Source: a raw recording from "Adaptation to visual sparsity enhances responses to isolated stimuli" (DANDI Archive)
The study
The authors image genetically targeted motion-vision neurons in the optic lobe of living, head-fixed fruit flies by two-photon microscopy while the fly views light and dark patterns. They ask how these cells adapt to stimulus sparsity, that is, whether contrast changes are rare and isolated or dense.

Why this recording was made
It is one of many in the collection, not chosen for what it shows. Mi1 neurons (ON-pathway medulla cells) in a female, 2-7 days old (w-/+; GACh3.0/+; R19F01/+), express GRAB-ACh3.0, brighter with more extracellular acetylcholine at the cells. Top: fluorescence, background subtracted. Bottom: difference from each pixel's clip median (grey none, white brighter, black dimmer), more heavily smoothed. One optical plane; first minute (0-59.62 s) of 15 min; 156 frames, each averaging 5 raw frames, about 0.38 s apart at the stated 13 frames/s (the file also carries a conflicting rate of 3). Stimulus types and times, scale and orientation are not recorded. Speckle is photon noise; paired black and white edges may be tissue motion, faint stripes stray light. Alignment jumps were undone in 97 raw frames; bleaching was not corrected.

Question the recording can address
Does the acetylcholine signal at Mi1 cells change during this minute of a visual stimulation experiment, and if so where and when?

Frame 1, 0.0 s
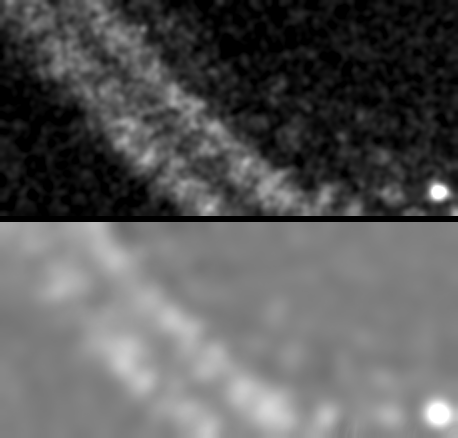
Mi1 neurons are columnar cells of the fly medulla, one per visual column, each sending a neurite through the layers with tufts of branches at particular depths. From other work, photoreceptors drive the lamina cell L1, whose glutamate inhibits Mi1. Light quiets L1, Mi1 depolarizes, and it releases acetylcholine onto T4, the first direction-selective ON cells. Here Mi1 carries GRAB-ACh3.0 on its membrane, so the sensor reports acetylcholine reaching Mi1 from any source, including Mi1 itself and cholinergic neighbours. The experiment asks how such signals adjust when contrast changes are rare or dense.

The sensor outlines two roughly parallel, patchy bands joined by dimmer tissue, probably two layers of Mi1 arbors with the neurites between them; which layers they are cannot be told. The compact, very bright spot apart from the bands could be a cell body or a neurite in cross-section.

Both bands, and the spot, start above their clip median, while the tissue around them is near it. Acetylcholine may be high at the start, perhaps because the scan laser or display has just come on, but early fluorescence that later bleaches would look the same, strongest where the sensor is densest. Later frames should help separate these.

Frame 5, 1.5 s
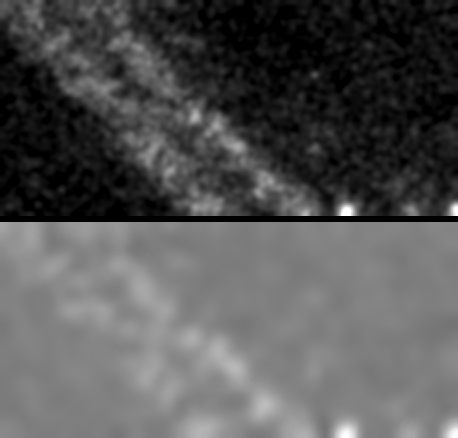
The medulla is shifting under the microscope while the sensor signal on both Mi1 arbor layers falls from its high start. The very bright spot slides to the edge of the imaged area, comes back, weakens and slides out again, while a second compact spot sharpens near the end of the inner band. Cell bodies or neurites are probably passing through the thin optical plane as the brain moves sideways and in depth, although imperfect alignment could add to the sideways part. In head-fixed flies, muscle contractions and proboscis or leg movements commonly cause such motion.

Followed as they move, the arbors drop from about 50% above their usual level to about 30% by 1.2 s, then hold there. Bleaching could do this, and so could acetylcholine released when the display or laser came on and then cleared. In three of four other flies with the same sensor in Mi1, the signal also starts high and falls within about 1.5 s, which fits either. The inner band looks crisper at 1.5 s without brightening much, so that is probably focus. The spot's high starting signal may largely reflect its position.

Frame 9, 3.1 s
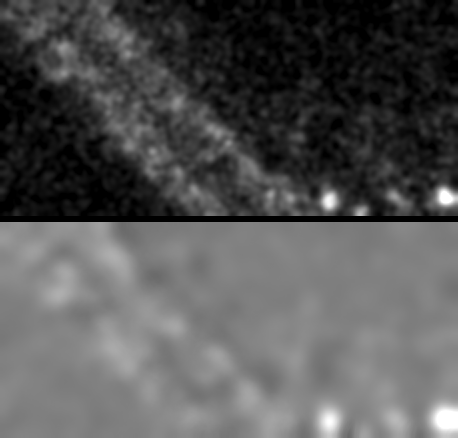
The medulla is still rocking, and its motion explains most of what the sensor does here. A row of at least four compact Mi1 profiles comes into view beyond the end of the inner band by 1.9 s, holds at 2.3 s, slips back and blurs or fades at 2.7 s, then returns at 3.1 s in nearly the same arrangement. Separate release events would not move the profiles together and restore their spacing, so the tissue is shifting as a piece, probably partly in depth. The row could be cell bodies or neurites cut across. The bright spot at its far end may be the one that slid out earlier, so that loss was probably displacement.

The two arbor layers dim modestly with the profiles at 2.7 s. A patch in the outer layer returns when the tissue does, looking ring-like at 3.1 s, perhaps one column's arbor. Both layers stay above their clip median, so early bleaching or higher acetylcholine remains possible, but no separate acetylcholine response stands out.

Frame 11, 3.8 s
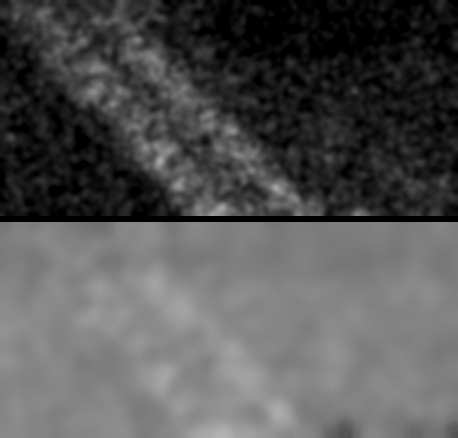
The medulla shifts again and carries the row of compact Mi1 profiles out of the imaged area, so their loss does not report a fall in acetylcholine. By 3.5 s only one profile remains, cut off at the edge, while both arbor layers and the ring-like patch in the outer layer have moved roughly the same way. By 3.8 s only a faint trace of the row is left and the ring is no longer distinct, probably because that arbor has slipped out of focus. Dark patches at the edge in the difference image suggest some profiles usually sit there, so the tissue is now away from its typical position.

The two arbor layers keep a modest excess of about 20 to 25% despite this displacement. There is little matching darkness beside them, so displacement alone seems insufficient. At 3.8 s the inner layer nearer the profiles gains a little, just as photon noise rises in the tissue-free background, a sign of stray display light. A response to light could be starting, but focus could also add to so small a change.

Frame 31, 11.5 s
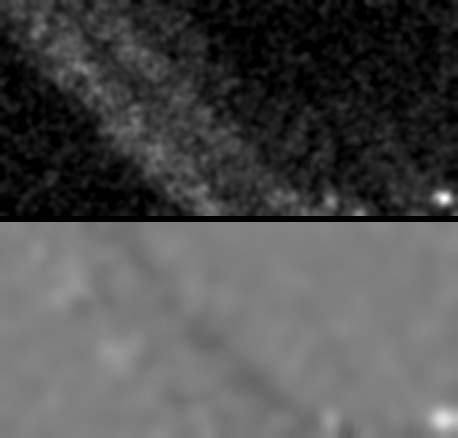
Acetylcholine now rises around the Mi1 arbors in repeated brief pulses, very probably driven by the display. Both layers and the tissue between them brighten together at 4.2, 6.2, 8.1 and 10.0 s, by about 30 to 55% above their usual level, and are back near it within 0.8 s. In the first three pulses the tissue shifts little sideways and the compact profiles stay mostly out of view, so movement does not explain them.

Photon noise in the tissue-free background shows stray display light coming on with each pulse and lasting about 1 s. That light has been subtracted, and the arbors fade before it ends, so it is not the signal. Other Mi1 flies show pulses at nearly the same moments, with this sensor or with a calcium indicator. The simplest reading is a large flash: L1 releases Mi1 from inhibition, and Mi1 or cholinergic neighbours such as Tm3 [PMC8891015] release acetylcholine transiently as light comes on.

Movement is added to this. The bright profile comes in at the edge at 10.4 s and fully at 11.5 s, when the inner layer is below its median, probably from loss of focus.

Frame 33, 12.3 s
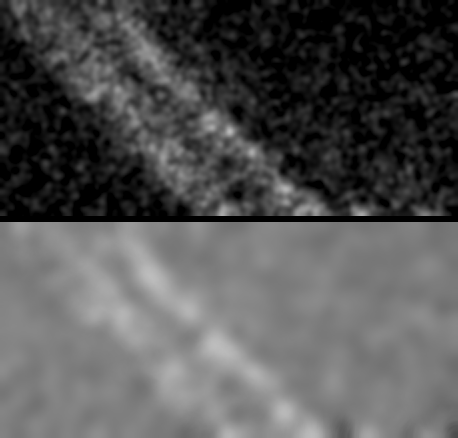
A fifth pulse of acetylcholine reaches the Mi1 arbors, 2.3 s after the last one began. At 11.9 s display light returns, seen as extra photon noise in the tissue-free background, and part of the outer layer is already slightly raised. By 12.3 s both layers are about 36% above their usual level, the inner one most, and the tissue between them has brightened too. Other Mi1 flies with this sensor peak within about 0.4 s of this moment, and Mi1 calcium peaks then in another fly. This is the timing expected if light onset frees Mi1 from L1 inhibition and cholinergic ON cells, Mi1 included, release transmitter.

The medulla also swings between these frames, which changes how the pulse looks. At 11.9 s the very bright profile is sliding out at the edge and both layers are diffuse. By 12.3 s that profile is gone and the inner layer is a narrow, beaded band. A return to focus therefore probably exaggerates the inner layer's gain, but it would not explain the same timing in other animals.

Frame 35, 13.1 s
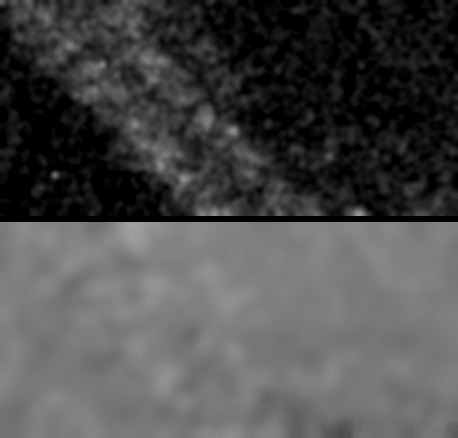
The acetylcholine pulse at the Mi1 arbors ends quickly. Sensor signal falls from about 36% above its usual level to about 9% at 12.7 s, and at 13.1 s both layers sit at their median. Photon noise in the tissue-free background is still raised at 12.7 s, so the response fades while the display light is still on. That suggests the cells signal the brightening more than steady light, with acetylcholinesterase then clearing the transmitter. In most other flies with this sensor the signal is also falling by now, so focus is not needed to explain the speed.

The tissue barely moves sideways. A bead in the inner layer and the cut-off profile at the edge keep nearly the same positions, and the very bright profile does not return. The crisp inner band becomes diffuse, then breaks into a rounded patch, a compact bead and dim stretches. A small shift in depth may contribute to that texture, but dimmer arbors would also stand out less from the photon noise.

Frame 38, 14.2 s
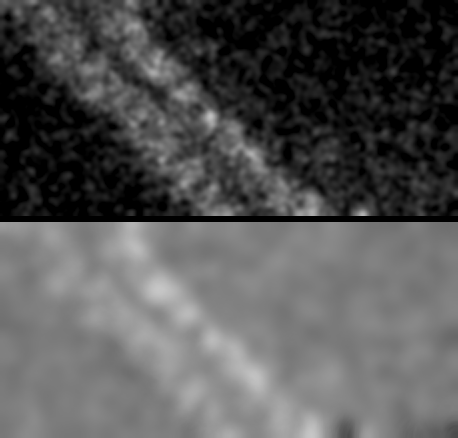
Another light-driven pulse of acetylcholine reaches the Mi1 arbors, the sixth in an almost regular series. At 13.5 s the inner layer is below its median in stretches while part of the outer layer sits above its own. Display light begins to return at 13.8 s, when only an outer patch is clearly raised. By 14.2 s both layers are about 39% above their usual level, the inner one most. The compact profile cut off at the edge ends near its earlier place, and the arbors shift little sideways.

Other Mi1 flies with this sensor peak at 14.2 to 14.6 s, and Mi1 calcium peaks at 14.2 s in another fly. A shared visual stimulus explains that timing; each fly's own body movement does not. From other work, Mi1 and Tm3 both supply cholinergic excitation to T4 [PMC8891015], so either could be a source here.

The inner layer also turns crisp and beaded as it brightens, so a small depth shift may enlarge its gain. Brighter arbors standing out better from photon noise would add to that impression.

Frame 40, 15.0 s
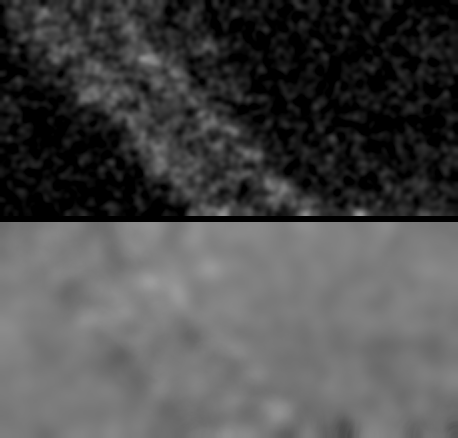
The sixth acetylcholine pulse clears from the Mi1 arbors almost as fast as it came. The excess falls from about 39% to 8% at 14.6 s and is gone at 15.0 s, although photon noise in the tissue-free background shows display light still on at 14.6 s. Several beads of the inner layer keep their positions as they dim, and so does the profile cut off at the edge. Dimming of arbors in place is what a transient response to light onset would look like.

The rest of the inner layer blurs at the same time. By 15.0 s the layer is broken into patches and the gap between layers stands out less, so a small shift in depth may add to the change.

The pulses at 4.2, 6.2, 8.1, 10.0, 12.3 and 14.2 s are about 2 s apart and each accompanies a flash of stray light. The pulses come back each time the display brightens, so Mi1 and its cholinergic neighbours recover within the roughly 1 s dark interval.

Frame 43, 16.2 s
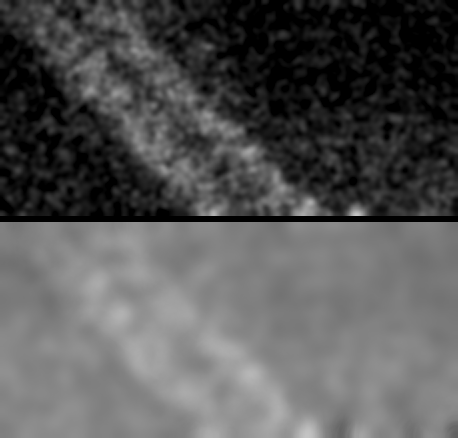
Acetylcholine rises at the Mi1 arbors for a seventh time as the display brightens again. Both layers stay near their median at 15.4 and 15.8 s, apart from a weak early gain in part of the outer layer. By 16.2 s both exceed it along much of their length, by about 37%, and the tissue between them brightens as well. The profile cut off at the edge stays nearly in place, and some inner-layer beads brighten roughly where they were.

The series has run at nearly 2 s intervals since 4.2 s. The surrounding tissue barely brightens, which argues against stray display light as the signal, although extra photon noise in the background marks that the light is on. Most other Mi1 flies with this sensor peak within one frame of this moment. A repeating flash that excites ON cells across many columns explains all of this, with acetylcholine coming from Mi1 itself or cholinergic neighbours. Peak size has changed little over the last four pulses, so the response shows no clear adaptation here.

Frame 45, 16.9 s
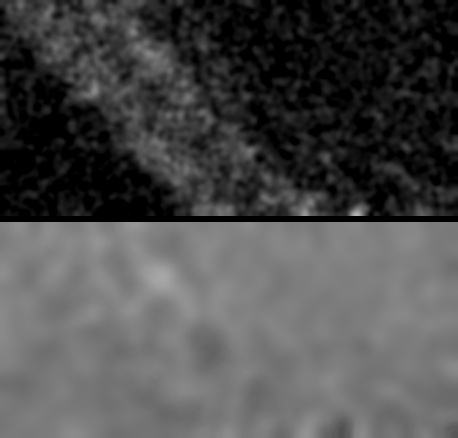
Acetylcholine clears from most Mi1 arbors, so the seventh pulse is as brief as the others. By 16.5 s most of both layers is back near the median, leaving one patch in the outer layer and a short run of beads in the inner layer raised. By 16.9 s those have faded too. Part of the inner layer around the beads is now below its median, while a stretch farther from the compact profiles sits above its own.

Photon noise in the tissue-free background is highest at 16.5 s, so the signal is already falling while the display light is on. This repeats the transient response seen after earlier flashes. The last patches could be columns where transmitter lingers.

The profile cut off at the edge stays nearly in place, so a large sideways slide is unlikely. The inner layer does change from crisp beads to a broken, diffuse band, and the raised patch at 16.9 s is not one of the earlier ones, so a small depth shift may shape these leftovers.

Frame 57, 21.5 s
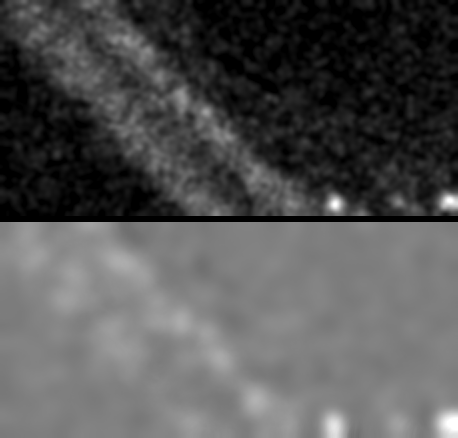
The flashing has stopped, and acetylcholine now stays high at one group of Mi1 columns. No whole-layer pulse comes near 18.2 s, when the next was due, and photon noise in the tissue-free background stays low. Instead a patch far from the compact profiles brightens in both layers at 18.5 s and reaches about 40 to 50% above its usual level by 19.2 to 19.6 s, while the arbors nearer the profiles stay close to their median. The patch keeps its place along the layers as the profiles slide out and is still raised at 20.0 s, which fits release better than motion. The two patches face each other, as expected if the same columns receive acetylcholine at two depths.

The inner layer's gain then extends toward the profiles, covering most of its length by 20.8 to 21.5 s, while the outer patch weakens. The inner band also turns crisp and the profiles move back in, so focus contributes late.

In another fly with this sensor and one with a calcium indicator in Mi1, part of the signal also stays raised during this period. A lasting local stimulus is therefore likely, though what it was is not recorded.

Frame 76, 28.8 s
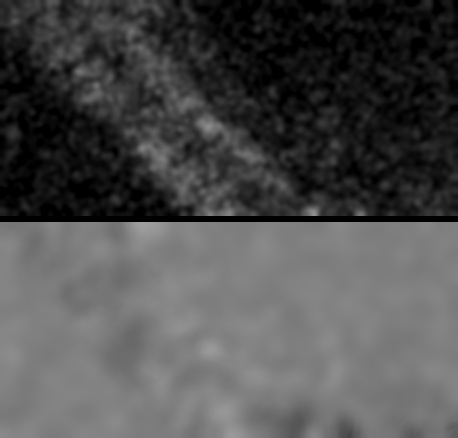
A wave of acetylcholine passes along the Mi1 columns at the end of this stretch, probably as a bright edge or bar crosses the fly's view. At 26.9 s the far and middle parts of both layers rise, the middle by about 47%. At 27.3 s the peak has moved on through the middle, at 27.7 s it reaches the stretch nearer the compact profiles, and by 28.8 s little is left. Both layers take part at each place, as neighbouring columns would if excited in turn. All five other Mi1 flies, including the one imaged for calcium, respond between about 26.5 and 27.7 s, so this is not one animal's movement.

Before this, the longer local signal declines. The far columns fade by about 24 s, the stretch nearer the profiles is modestly raised at 24.2 to 24.6 s, and both are near baseline by 25.8 to 26.2 s.

The medulla keeps rocking. The profiles slide toward the edge by 23.8 s, return by 25.4 to 26.5 s and are mostly cut off again by 27.7 s. At 26.5 s bright stripes along both layers have darker stripes beside them, the mark of displaced arbors rather than added acetylcholine.

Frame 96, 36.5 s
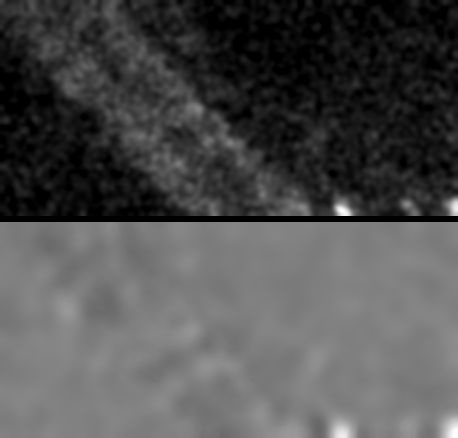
The medulla drifts and then carries the compact Mi1 profiles back into view, while the Mi1 arbors show no sustained acetylcholine rise. The profiles all but vanish by 30.0 to 31.5 s, creep back at the edge by 32.7 to 33.8 s, stand fully in view at 35.8 s and are partly cut off at 36.5 s. A bead in the inner layer, probably the same arbor throughout, ends displaced in the same direction, so the tissue is moving as a piece. The brightening profiles therefore need not report release.

The arbor changes in between are small and brief. Two facing patches far from the profiles rise slightly at 31.2 s and are fading by 31.5 s; some other flies with this sensor also show small rises near 31 s, so a weak local acetylcholine response is possible. The inner layer nearer the profiles rises at 33.8 s as it turns crisp, then is diffuse and nearer its median at 35.4 s, which focus explains better. At 36.5 s bright and dark patches lie side by side in the layers, again favouring displacement over a change in transmitter.

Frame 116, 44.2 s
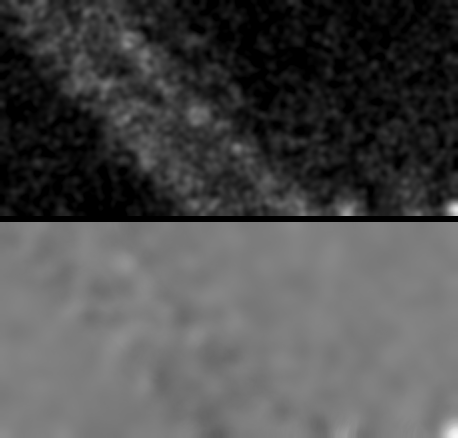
Acetylcholine rises at two groups of Mi1 columns in turn, the second time as a travelling wave. From 36.9 to 38.1 s both layers and the gap between them are raised by about 20 to 33% near the compact profiles. That fades by 38.5 s. At 38.8 s the middle stretch of both layers, the outer one most, jumps by about 35 to 40%; at 39.2 s the peak has moved to the stretch farthest from the profiles, and by 40.0 s it is gone. All other Mi1 flies peak between about 38.1 and 39.2 s, the calcium fly included, and several begin with a smaller rise near 37 to 38 s. A small bright stimulus followed by a moving edge would fit, each exciting the columns that look at it.

The wave runs away from the profiles, opposite to the one at 26.9 to 27.7 s, so its direction probably follows the stimulus rather than the tissue.

The medulla keeps rocking. A dark strip beside the inner layer at 39.2 s shows displaced tissue, and at 41.5 s the profiles return with only mixed bright and dark stripes in the layers. By 44.2 s both layers are near or slightly below their median.

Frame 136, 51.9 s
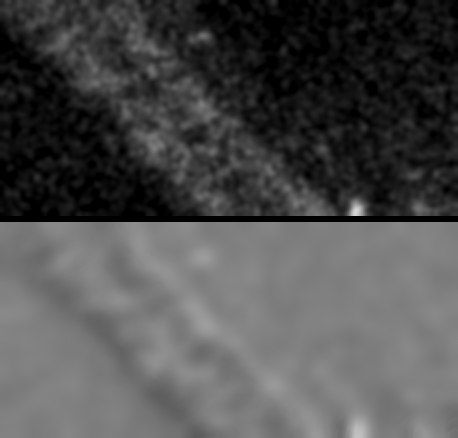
A third wave of acetylcholine crosses the Mi1 columns, this time toward the compact profiles. At 45.4 s the stretch far from the profiles rises by about 40% in both layers. At 45.8 s only its far end stays clearly raised, and at 46.2 to 46.5 s the stretch nearest the profiles rises by up to 37%, before all of it fades by 46.9 s. The arbors between show little gain, so the wave may have passed them between frames or excited them less. Other Mi1 flies respond between 45.4 and 46.5 s, and in the calcium fly activity plainly crosses the columns then. A bright edge moving over the fly's view is the likely cause, with acetylcholine from Mi1 or its cholinergic neighbours following it.

Afterwards movement dominates. The profiles come fully into view at 46.9 to 48.1 s while the layers darken, then retreat. At 51.9 s a dark stripe lines the outer layer's outer edge and a bright one the inner layer's opposite edge, showing that both layers have shifted together toward the inner side, not that one layer is releasing acetylcholine.

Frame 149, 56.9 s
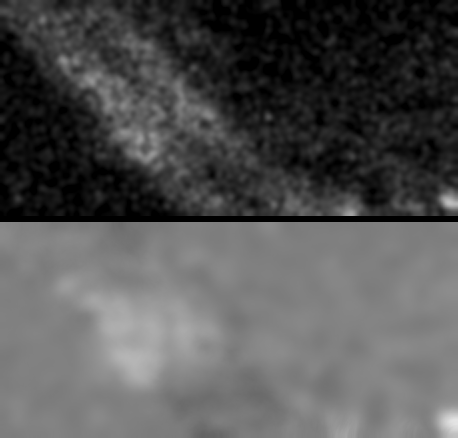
A fourth wave of acetylcholine enters the Mi1 columns, after a separate local rise elsewhere. At 56.2 s the middle stretch of both layers is below its median. At 56.5 s the end farthest from the compact profiles jumps by about 57%, and at 56.9 s the excess has moved into the middle stretch, up to about 42%, while the far end is already back. The profiles keep nearly the same arrangement, so sideways motion does not explain it. Both layers and the tissue between them brighten, and the rise ends abruptly along the layers, as expected when one group of neighbouring columns is excited at a time. Other Mi1 flies respond between about 55.4 and 57 s, and activity crosses the columns in the calcium fly. The front moves toward the profiles, so a bright edge is probably crossing the fly's view.

The earlier rise covers both layers and the gap near the profiles from 54.2 to 55.0 s, by about 20 to 27%, and largely fades by 55.4 s amid displacement stripes. Several other flies show a small rise then too, so it is probably a response to a small local stimulus.

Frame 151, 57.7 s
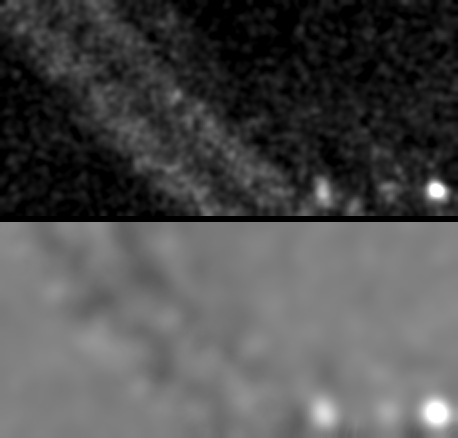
The acetylcholine wave dies away along the Mi1 layers. At 57.3 s a weaker excess survives in the middle of the outer layer and the adjoining gap, and by 57.7 s it is largely gone. The stretch nearest the compact profiles does not rise clearly above its median, so in this plane the wave is not seen to cross every column. The fall within about 0.4 s matches the speed with which the earlier light-driven pulses ended, and other flies with this sensor lose their signal at about the same time. Clearance by acetylcholinesterase after the stimulus has passed would produce this.

The medulla also changes position as the signal fades. The profile cut off at the edge barely moves at first, but another appears beside it and the one nearest the inner layer turns diffuse. By 57.7 s the profiles have slid inward, with the very bright one sharp and fully in view, and the layers carry patchy bright and dark stripes. Displacement therefore dominates the last frame, and the deep dimming there need not mean that acetylcholine fell below its earlier level.

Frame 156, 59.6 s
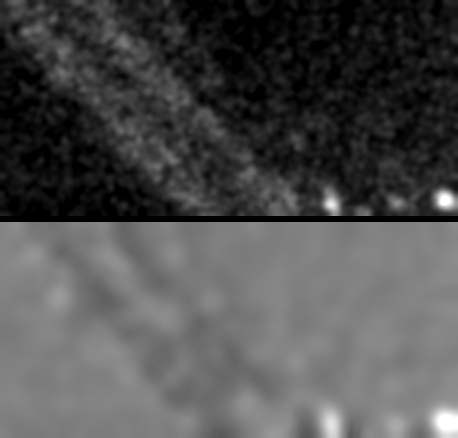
The medulla slides part of the way back and then nearly settles, and no new acetylcholine rise appears at the Mi1 arbors. The very bright profile smears at 58.1 s as it moves toward the edge, is cut off at 58.5 s, then returns slightly and holds with its neighbours. The profiles keep their spacing, so the tissue has moved as a piece. Other Mi1 flies are also quiet now, so the stimulus is probably between events.

Even with the profiles steadier from 58.9 s, both arbor layers stay below their medians along the stretch nearer the profiles. The level between responses has drifted down by roughly 20% since 5 to 6 s, which slow bleaching would produce, with focus and lower acetylcholine as possible additions. Farther away, each layer is bright on its outer side and dark on its inner side, so the arbors are displaced outward, opposite to 51.9 s.

This minute therefore contains seven brief whole-layer pulses tied to flashes, one longer local rise, and four brief events that move along the columns. Their timing is shared between flies, but the stimulus itself still has to be inferred.

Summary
Mi1 neurons relay light-increment signals through the fly medulla, one cell per visual column. From other work, L1 releases them from inhibition at light onset, and with Tm3 they give T4 its cholinergic excitation [PMC8891015]. GRAB-ACh3.0 on Mi1 reports acetylcholine from Mi1 itself or from cholinergic neighbours.

Two Mi1 arbor layers started with excess signal, part of it probably unbleached sensor. Both then brightened by about 30 to 55% in seven brief pulses, at 4.2, 6.2, 8.1, 10.0, 12.3, 14.2 and 16.2 s, each with a flash of stray display light. A local rise in columns far from the compact profiles began at 18.5 s and faded by about 24 s. Waves then moved along both layers at 26.9-28.1, 38.8-39.6, 45.4-46.5 and 56.5-57.3 s; local rises near the profiles came at 36.9-38.1 and 54.2-55.0 s. Throughout, the medulla rocked through the thin optical plane, carrying compact profiles, probably cell bodies or neurites, in and out together.

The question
Yes. The acetylcholine signal changes repeatedly, first across all imaged columns at once, later in a few columns at a time. Movement adds stripes, sharpening and blurring, but does not explain the main events: five other Mi1 flies, one imaged for calcium, respond at closely matching times, and responses do not track sideways displacement. Stray light is not the signal, since it was subtracted, outlasts each pulse and barely affects the surroundings. The responses are therefore very probably visual, although stimulus identity is inferred, not recorded. Slow dimming of the arbors by 59.6 s could be bleaching, focus or less acetylcholine.

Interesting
1. Each of the seven pulses peaks within about 0.4 s of the light coming on and falls while it is still on. Acetylcholine at Mi1 thus seems to report brightening more than steady light. Confidence is high for the timing, moderate for the cause, because movement distorts single frames. Flashes of different lengths, imaged faster, would test this.

2. Waves run in opposite directions along the layers: toward the profiles at 26.9, 45.4 and 56.5 s, away at 38.8 s. Moving bright edges probably excite neighbouring columns in turn. Confidence is fairly high for the movement of the signal, moderate for its cause. Aligning it with the logged stimulus and mapping each column's position in visual space would settle this.

3. One group of columns kept a raised signal for several seconds from 18.5 s, in both layers, unlike the brief pulses. A lasting local stimulus may hold release up. Confidence is moderate: another sensor fly and the calcium fly show something similar, but focus shapes the later part. Silencing release from Mi1 alone would show whether this acetylcholine is its own, and an acetylcholine-insensitive sensor mutant would control for movement and bleaching.

